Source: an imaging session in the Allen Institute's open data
# A visual neuron's inputs work in two alternating shifts

When a mouse runs for two minutes past the same moving stripes, one might expect the same synapses to report those stripes throughout. On the neuron described here they did not. One set of inputs carried the stripes at the start of a long run. After about a minute it gave way, within seconds, to another set, and later the two changed back. The average across all inputs hardly moved, so a recording of the total would have missed the exchange.

The session was designed to look for something else: a signal that the visual world has failed to move as the animal expected. These inputs gave little sign of one. Nearly all of them reported where the stripes were, and that simple property explains much of what looked, in one of them, like a response to surprise. All of this comes from one neuron in one mouse.

## The cell and the experiment

The neuron lay 130 µm below the surface of primary visual cortex, in upper layer 2/3, in a male mouse four and a half months old. It was presumably a pyramidal cell. Such cells collect thousands of excitatory synapses from layer 4, from their neighbours, and from more distant cortex and thalamus. One influential theory holds that some of them compare a prediction based on movement with what the eyes deliver.

The cell carried two fluorescent sensors. A green one, iGluSnFR4f, reports glutamate arriving at individual synapses (Aggarwal et al., 2025). A red one, RCaMP3, reports calcium, here a stand-in for the cell's own firing. A fast two-photon microscope followed the cell body and thirteen stretches of dendrite, in two planes about 22 µm apart, for 72 minutes. The plane of the cell body was lost for 28% of that time, mostly during vigorous running. The microscope resolved 93 active sites of glutamate release, which I call inputs. Signal sizes are percentages of resting fluorescence.

The head-fixed mouse was free to run on a wheel. It first saw brief gratings drifting in 14 directions. Then, for 26 minutes, the wheel drove a striped pattern across the screen. Now and then the pattern halted, vanished, or turned by 45° or 90° and drifted on its own, for a third of a second, 35 times each. Later came the brief gratings again, other grating series, a replay of faster stripe motion unrelated to the wheel, films and small patches. The mouse ran for 61% of the coupled period. Its earlier experience of this coupling is unknown.

## Almost every input tracks the position of the stripes

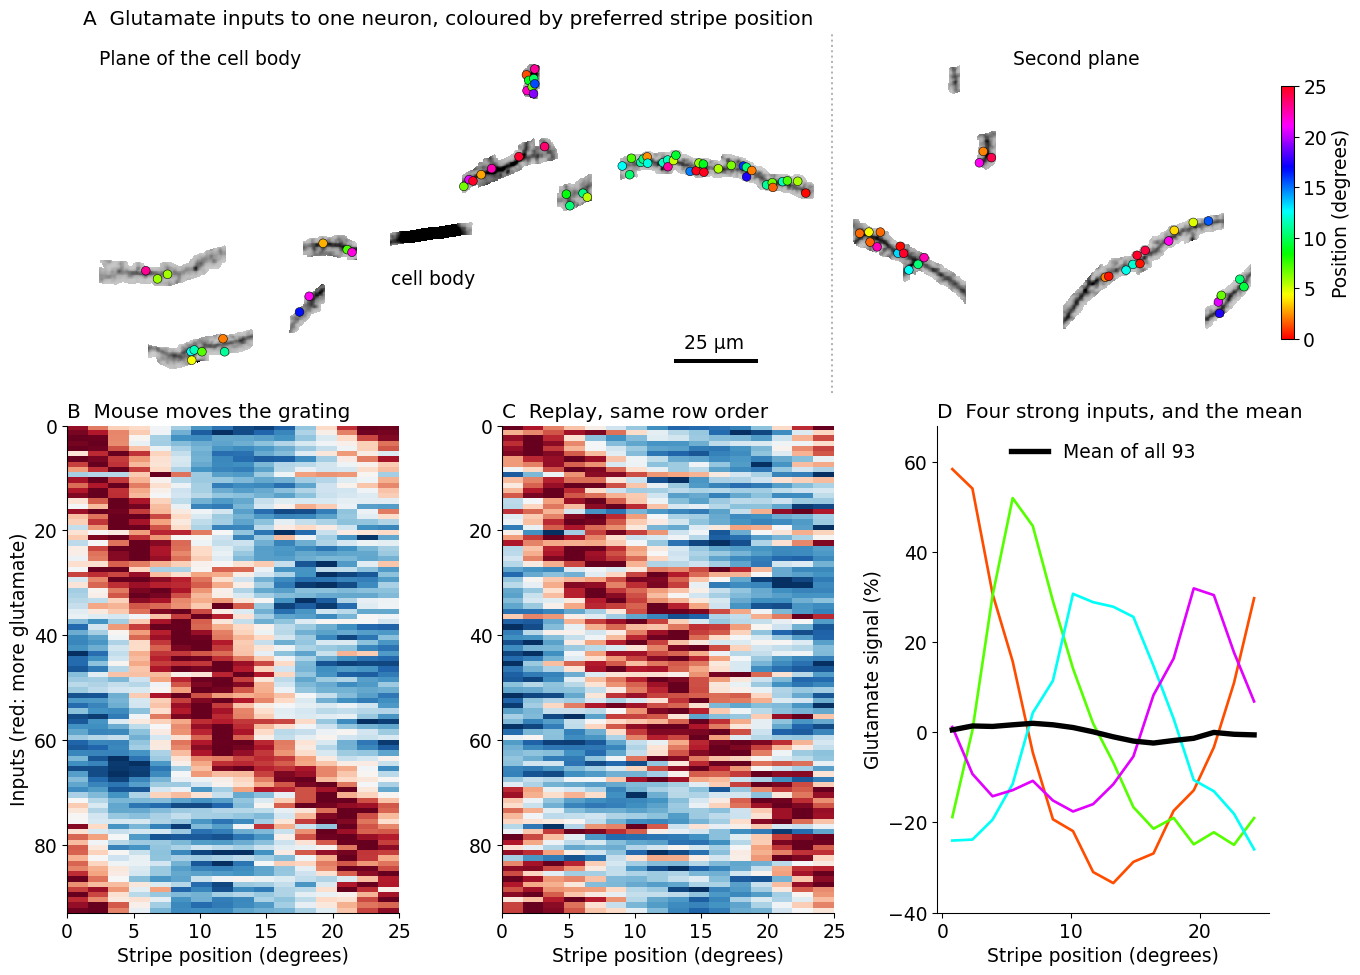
The pattern repeated every 25° of visual angle. As the mouse pushed it along, 85 of the 93 inputs rose and fell with each passing stripe, each peaking at its own position (A, B). I call the size of this swing, measured from its middle to its peak, the stripe response. It was 6% in the median input and 39% in the strongest.

The inputs were following the screen rather than the legs. During replay, when stripe speed and running speed were unrelated, 90 inputs locked to the stripes, in nearly the same order (C). Preferred positions differed by a median of 2°, mostly through a shift common to all. The signal trailed the screen by 80 to 100 ms. A readout of the inputs learned in the coupled period located the stripes during replay with a median error of 2.7°, where guessing gives about 6.3°. The inputs also needed motion: when the stripes stood still, the signal of position shrank to about a sixth.

Because the inputs preferred different positions, they largely cancelled (D). Their sum kept only 22% of the swing it would have had if they had all peaked together. Randomly scattered preferences would keep about 11%, so this needs no special wiring. Inputs on the same stretch of dendrite were only slightly more alike than inputs on different stretches. The cell's dendritic calcium swung by just 1%, and the cell body showed no detectable swing in the coupled period.

This resembles the classical account of a complex cell, which becomes indifferent to stripe position by pooling simple cells that each care about it. The resemblance has a limit. This grating drove the cell poorly, and calcium is slow, so its flat output is weaker evidence than the cancellation among its inputs.

## Two sets of inputs take turns

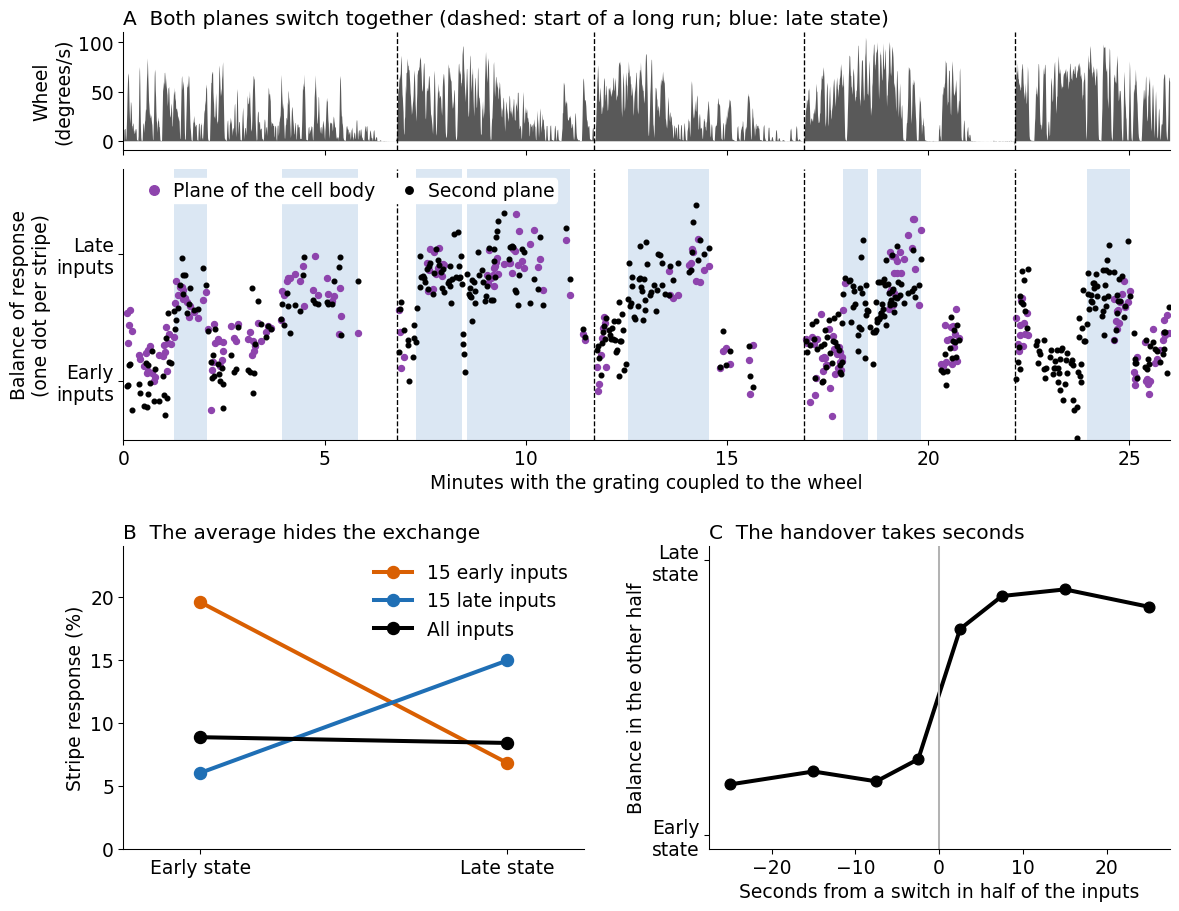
During the coupled period the inputs alternated between two states (A). I call them early and late, after their order within a long run. The two planes, read separately, agreed on the balance between them from one stripe to the next (correlation 0.77). The state changed about 16 times in 26 minutes and typically lasted about a minute.

I picked the 15 most clearly early and late inputs in one half of the period and measured them in the other (B). From the early state to the late one, the early inputs' stripe response fell from 20% to 7%. The late inputs rose from 6% to 15%, or to 13% without the most extreme one. The average of all inputs went only from 8.8% to 8.4%, and running speed was the same in both states. The handover was quick, with about two thirds of the change taking place within ten seconds (C).

Running seemed to influence the state without dictating it. The mouse made four long runs. Each began in the early state and passed into the late one, after 28 to 108 seconds. Five of the eight returns to the early state came around a pause. But the other three came in mid-run, and the late state also appeared during the short bursts of the first six minutes. Its correlation with the preceding 40 seconds or so of running was only 0.38. That link was weaker during replay and absent during the films, although the same balance of inputs still swung in both planes together (correlations 0.56 and 0.48).

Movement of the brain is the obvious rival, since a synapse that slips out of focus will seem to weaken. But measured movement did not predict the state, and early and late inputs occurred on the same stretch of dendrite. Resting fluorescence dimmed by only 5% at the early inputs as they lost two thirds of their response, which leaves room for a small optical share.

Gradual adaptation to the stripes fits poorly with quick switches and with returns in mid-run. More probably something changes for many presynaptic cells at once. Arousal is one candidate. In other work, it alters the output of the retina (Schröder et al., 2020), and firing in the visual thalamus follows pupil dynamics over seconds to minutes (Crombie et al., 2024). A change in the pupil, eyelid or gaze itself is another, although a large sideways glance would move all preferred positions together, and their common shift was only about 1°. No record of the eye was available to decide between these guesses.

## Slow changes in strength seem to come from upstream

Inputs also came and went on other schedules. One roughly tripled its stripe response, to 88%, for four minutes and later fell back to 24%. Its six neighbours within 5 µm did not follow, averaging 8% before the episode and 6% during it. Yet a few distant inputs did, including one in the other plane that rose from 8% to 29%. In general, close neighbours shared almost none of their slow changes in strength (mean correlation 0.03).

Two pairs broke this rule. In each, the two inputs flickered together from one moment to the next, with correlations of 0.22 and 0.21, against a median of 0.003 among some 4,200 pairs. The partners preferred the same stripe position to within about 1°. They also waxed and waned together over half-minute periods, with correlations of 0.92 and 0.84. One pair was 3 µm apart, where some shared light or glutamate is conceivable. The other was 16 µm apart along one dendrite, with other inputs between them.

The simplest reading is that each pair is one axon making two contacts. If so, the slow changes arise mostly in the sending neuron or in whatever drives it, rather than in the receiving patch of dendrite. This is an inference from activity in two pairs; the axons themselves were not seen.

## Running reaches the dendrites, but a halt adds nothing detectable

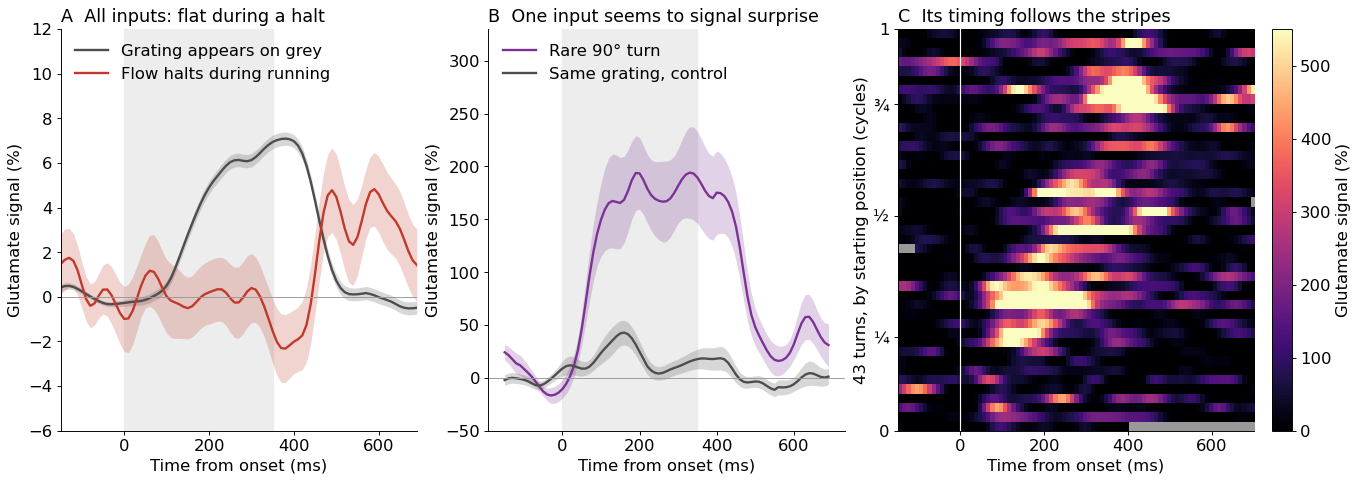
Some layer 2/3 neurons respond strongly when visual flow stops during running (Keller et al., 2012). Whether that is a prediction error, or ordinary preference for slow motion amplified by running, is debated (Muzzu and Saleem, 2021).

This cell did receive information about running. During replay, running raised glutamate at 26 inputs and lowered it at 12, for a net rise of about 3%, part of which may be brain movement. Stripe speed, as distinct from stripe position, affected only seven.

Yet glutamate did not rise during the 23 halts that interrupted running, 16 of which were seen in both planes. It changed on average by −0.8%, with a standard error of 1.2%, whereas an ordinary grating raised it by 5%, with a peak of 7% (A). The cell produced a calcium event after only 2 of all 35 halts. Glutamate tended to rise, by about 3%, after the halt ended, when the stripes jumped ahead and moved again, as visual inputs should.

The result is narrow. No single input responded reliably, but that says little, since 23 ordinary gratings typically reveal only one responding input. Halts were brief, and inhibition is invisible to this sensor. A neuron that signals mismatch through loss of inhibition would need no extra glutamate. This neuron, though, showed no clear halt response in its output either.

## Stripe position explains much of one input's apparent surprise

Nine inputs responded to the rare 90° turn, and one did so spectacularly (B above). It rose about 180% above rest, compared with 20% when the same grating appeared among the brief control gratings. A ninefold preference for the rare context would usually be taken as deviance detection.

Its timing points elsewhere (C above). Each turn began with the stripes wherever the wheel had left them, and the burst came early or late accordingly. Across the starting positions that produced clear bursts, the delay grew by about 450 ms per stripe cycle, close to the 500 ms that the grating's drift predicts. The input was waiting for a stripe to reach one place. Control gratings always started at the same position and drifted through only 0.7 of a cycle, apparently missing that place. The input responded just as strongly to the eight such turns during replay, so it did not depend on the mouse controlling the screen.

Position may not explain everything. The eight turns that began near the control position still gave about 100%, half the response to the others but more than the controls gave.

The neuron's own output also leaves room for an effect of context. It produced a calcium event after 17 of 68 rare turns of either size, against 14 of 131 matching control gratings (25% against 11%, p = 0.01). The pattern's brief vanishing drew an event just as often, 8 times in 32, so any abrupt change of image may suffice. The cell's average calcium response to turns was not reliably larger than to controls, and only 1 of 16 turns in replay drew an event. Rarity, recovery from adaptation and starting position all differed between the conditions, so this excess cannot be assigned to prediction.

## Brief gratings drive most inputs and suppress a few

Brief gratings raised glutamate at 76 inputs, and 53 inputs were tuned for direction, with every orientation represented. The clearly driven inputs reached half their response at a median of 160 ms, most of them between 110 and 220 ms. Dendritic calcium followed at about 230 ms. In a series of identical gratings, average glutamate during each was the same whether the preceding pause had lasted 0.13 or 1.5 seconds.

Three inputs behaved in the opposite way. They were active on a blank grey screen, and gratings cut their signal by 13 to 39 percentage points, reaching half of that fall within 110 to 130 ms. The two most strongly affected were suppressed by every direction. They resemble the suppressed-by-contrast cells known from retina, thalamus and cortex, though their source here is unknown. The strongest was just as active when stripes stood still as on grey, and it fell when they vanished. It seems to bring the neuron excitation for as long as the image does not change.

## A fifth of the inputs foreshadow the cell's output

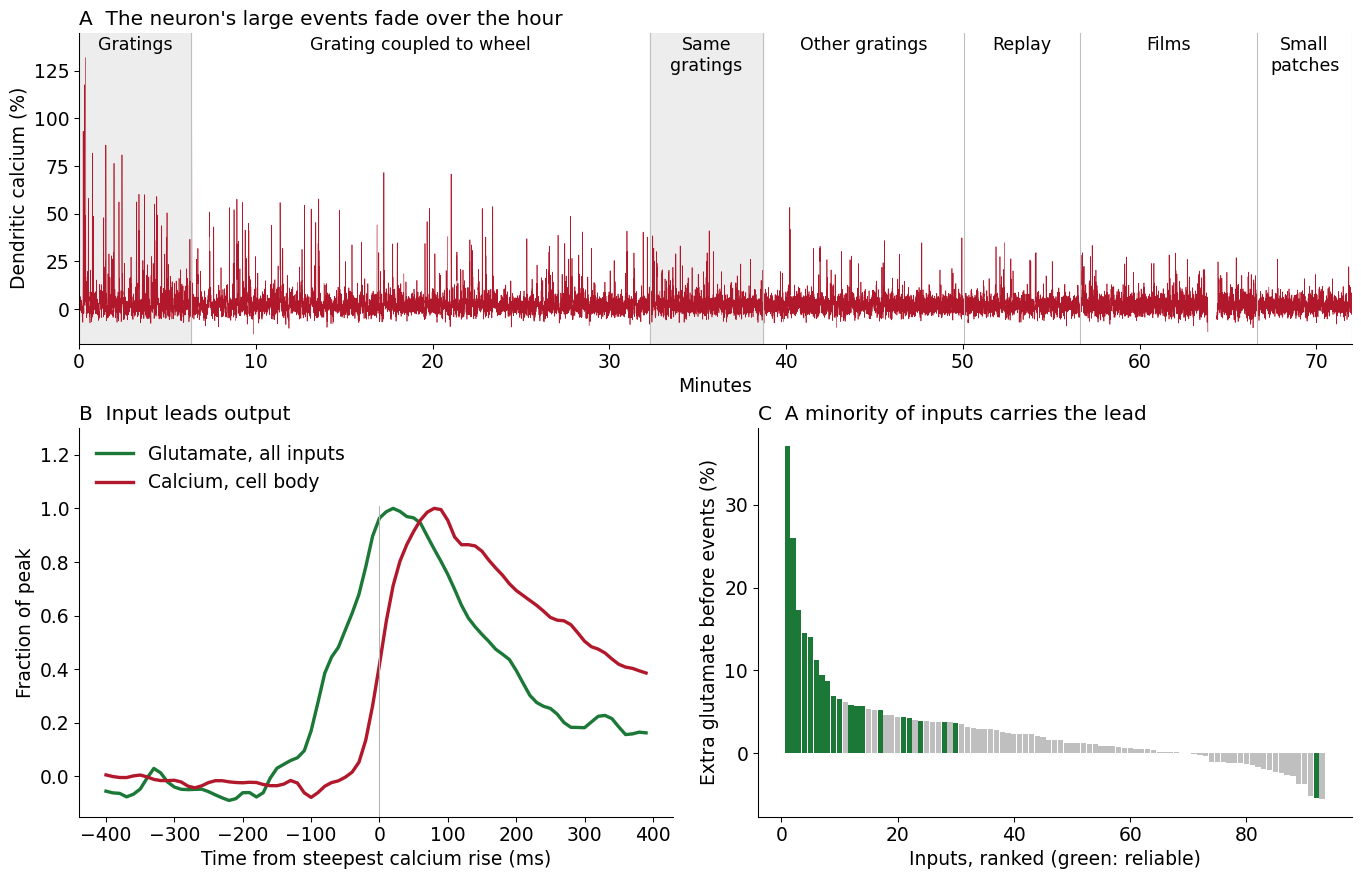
The neuron's calcium events were cell-wide. Of 244 events at the cell body, 96% also appeared in the dendrites of the other plane, as expected of spikes travelling back into the tree. They probably reflect bursts, with single spikes going undetected.

Glutamate began to climb about 100 ms before the steepest rise in calcium (B). The climb was uneven. Nineteen inputs were reliably more active just before events (C), and the top 19 chosen from half the recording supplied 50 to 60% of the extra glutamate in the other half.

Knowing which inputs were active helped to predict the output. On data set aside for testing, a weighted sum of inputs ranked a moment just before an event above an ordinary moment 68% of the time. The plain sum managed 60%, and chance is 50%. About 200 ms before the event, prediction was close to chance. Running speed and brain movement predicted little.

These inputs are unlikely to be firing the cell alone. More probably they belong to groups of neurons that become active together and contact the cell at many unseen synapses. Some may be local partners that share its drive.

## Large events fade while the input holds

The neuron was most active in its first minutes (A above). It produced 10.4 calcium events per minute during the opening gratings and 4.2 during the same set half an hour later. The average glutamate response to those gratings did not fall, going from 4.3% to 5.4% of a dimmer resting level. Nor did the small average calcium response in the dendrites, at 1.6% and then 1.7%. What the cell lost was its large, occasional events.

Growing inhibition or reduced excitability would fit, as would habituation of bursting. A tiring sensor or an effect of the laser cannot be excluded, since red fluorescence dimmed by 12% between the two periods. The cell could still be roused: the films, near the end, drew 6.3 events per minute. Running had no steady effect on the rate. It went with a fivefold lower rate between minutes 39 and 57, and made little difference before or after.

A steady total again concealed change underneath. The direction preferences of tuned inputs agreed moderately between halves of one grating period (correlation 0.45) but poorly across the half hour (0.17). Drift of focus or gaze could contribute to that. It is also what one would expect if, as in the coupled period, the neuron hears about the same stimulus from a changing set of partners.

